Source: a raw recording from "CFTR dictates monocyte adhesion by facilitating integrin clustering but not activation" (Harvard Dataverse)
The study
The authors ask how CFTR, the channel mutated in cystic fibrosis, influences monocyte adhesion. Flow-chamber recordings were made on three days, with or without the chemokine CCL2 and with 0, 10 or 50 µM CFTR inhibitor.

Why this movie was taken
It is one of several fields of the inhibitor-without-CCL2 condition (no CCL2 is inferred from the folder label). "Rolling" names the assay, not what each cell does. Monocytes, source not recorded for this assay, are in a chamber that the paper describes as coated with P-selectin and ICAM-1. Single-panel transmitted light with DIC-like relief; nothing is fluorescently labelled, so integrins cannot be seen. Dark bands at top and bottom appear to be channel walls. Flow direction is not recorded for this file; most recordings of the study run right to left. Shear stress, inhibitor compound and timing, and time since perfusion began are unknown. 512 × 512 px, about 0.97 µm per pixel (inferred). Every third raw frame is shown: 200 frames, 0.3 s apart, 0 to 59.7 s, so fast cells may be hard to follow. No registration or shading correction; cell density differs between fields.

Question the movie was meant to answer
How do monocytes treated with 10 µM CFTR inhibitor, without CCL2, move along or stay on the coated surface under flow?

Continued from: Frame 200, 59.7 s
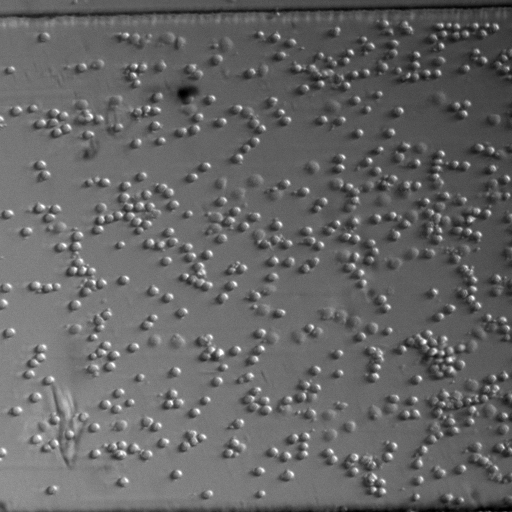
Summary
Monocytes resist flow through bonds to P-selectin and ICAM-1. Probably, PSGL-1–P-selectin bonds that break and re-form produce rolling; without CCL2, integrin activation by that chemokine is not expected. At 0.0 s several hundred round cells already lay on the floor, and their number rose by about a tenth during the minute. Flow then separated them by grip. Over any three seconds about half of the sharply focused cells moved less than 1.5 µm, and some fifty stayed within about 4 µm for the whole minute, such as a lone cell near the upper wall at the downstream end (allowing for the field shift at 23.1 s). Others rolled at roughly 1 to 15 µm/s. Clumps slipped in bursts, some at 150 µm/s or more (0.6 to 1.2 s, 20.7 to 21.0 s), before slowing. Groups split where members held unequally (10.5, 22.8, 44.4 s), slowed over open floor (12.3, 28.8 s), or piled against holding neighbours (39.9 s). Fresh clumps kept entering (48.3, 52.2, 57.6 s), and two merged into a moving mass by 58.8 s. Sharply focused cells remained round, so crawling or spreading did not visibly begin.

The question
Partly answered. With 10 µM inhibitor and no CCL2, monocytes show a broad mixture: holding for seconds to the whole minute, slow rolling, and abrupt release and recapture. The wall-side row and the pair downstream of it (30.0 to 36.9 s) show holding; the lone cell at 43.2 to 46.8 s shows steady rolling near 6 µm/s; 9.9 to 10.5 s and 57.0 to 59.7 s show release. Inhibited cells can therefore still tether and hold.

The holding fraction here, about 50% over three seconds, should not be read as the effect of the inhibitor. A sister field of this condition is similar (about 55%), but two others hold only about 6 to 7%, with median speeds near 1.6 to 1.9 µm/s against 0.3 µm/s here. Untreated fields overlap both values: one holds about 8% throughout, and another falls from about 60% to 5% within its minute. Differences between fields thus exceed any difference seen between treatments. Local flow, time since perfusion began, surface coating and crowding are likely causes, but none is recorded. Crowding and missing raw frames also limit tracking of fast cells. An answer needs known shear, replicate fields compared as sets, CCL2-treated fields, and proof that the inhibitor blocked CFTR.

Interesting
1. Dozens of monocytes hold all minute without spreading, yet cells in sister fields of the same condition mostly roll. The holding is clear; its cause is not. In neutrophils, P-selectin contact alone can activate β2 integrins under flow without chemokine, locally within a second and over the whole cell within minutes (PMC9692129), so primed integrins are possible here. Low local shear, durable selectin bonds or nonspecific sticking could also explain it, especially since blurred cells at another height also stay fixed. Beads to measure flow, blocking β2 integrins or P-selectin separately, a probe for active integrins, and uncoated chambers would separate these.

2. A rough-edged cluster near the lower wall stays at one site from 0.0 to 59.7 s. A few monocytes lie beside it by 2.7 s, about six by 14.7 s, and a small group persists there to the end. It may contain activated platelets, whose P-selectin could capture monocytes. I am moderately confident in the association, but not in the platelets. CD41 and P-selectin staining, or platelet depletion, would test it.

3. Clumps fail suddenly, catch and regroup, yet can roll right over attached monocytes without removing them (48.3 to 50.1 s). PSGL-1–L-selectin contacts between cells may contribute to capture, but crowding is a strong alternative, and these crossings suggest that cell–cell contacts are often weaker than floor bonds. Blocking L-selectin and repeating at low density, with full-rate tracking, would distinguish them.

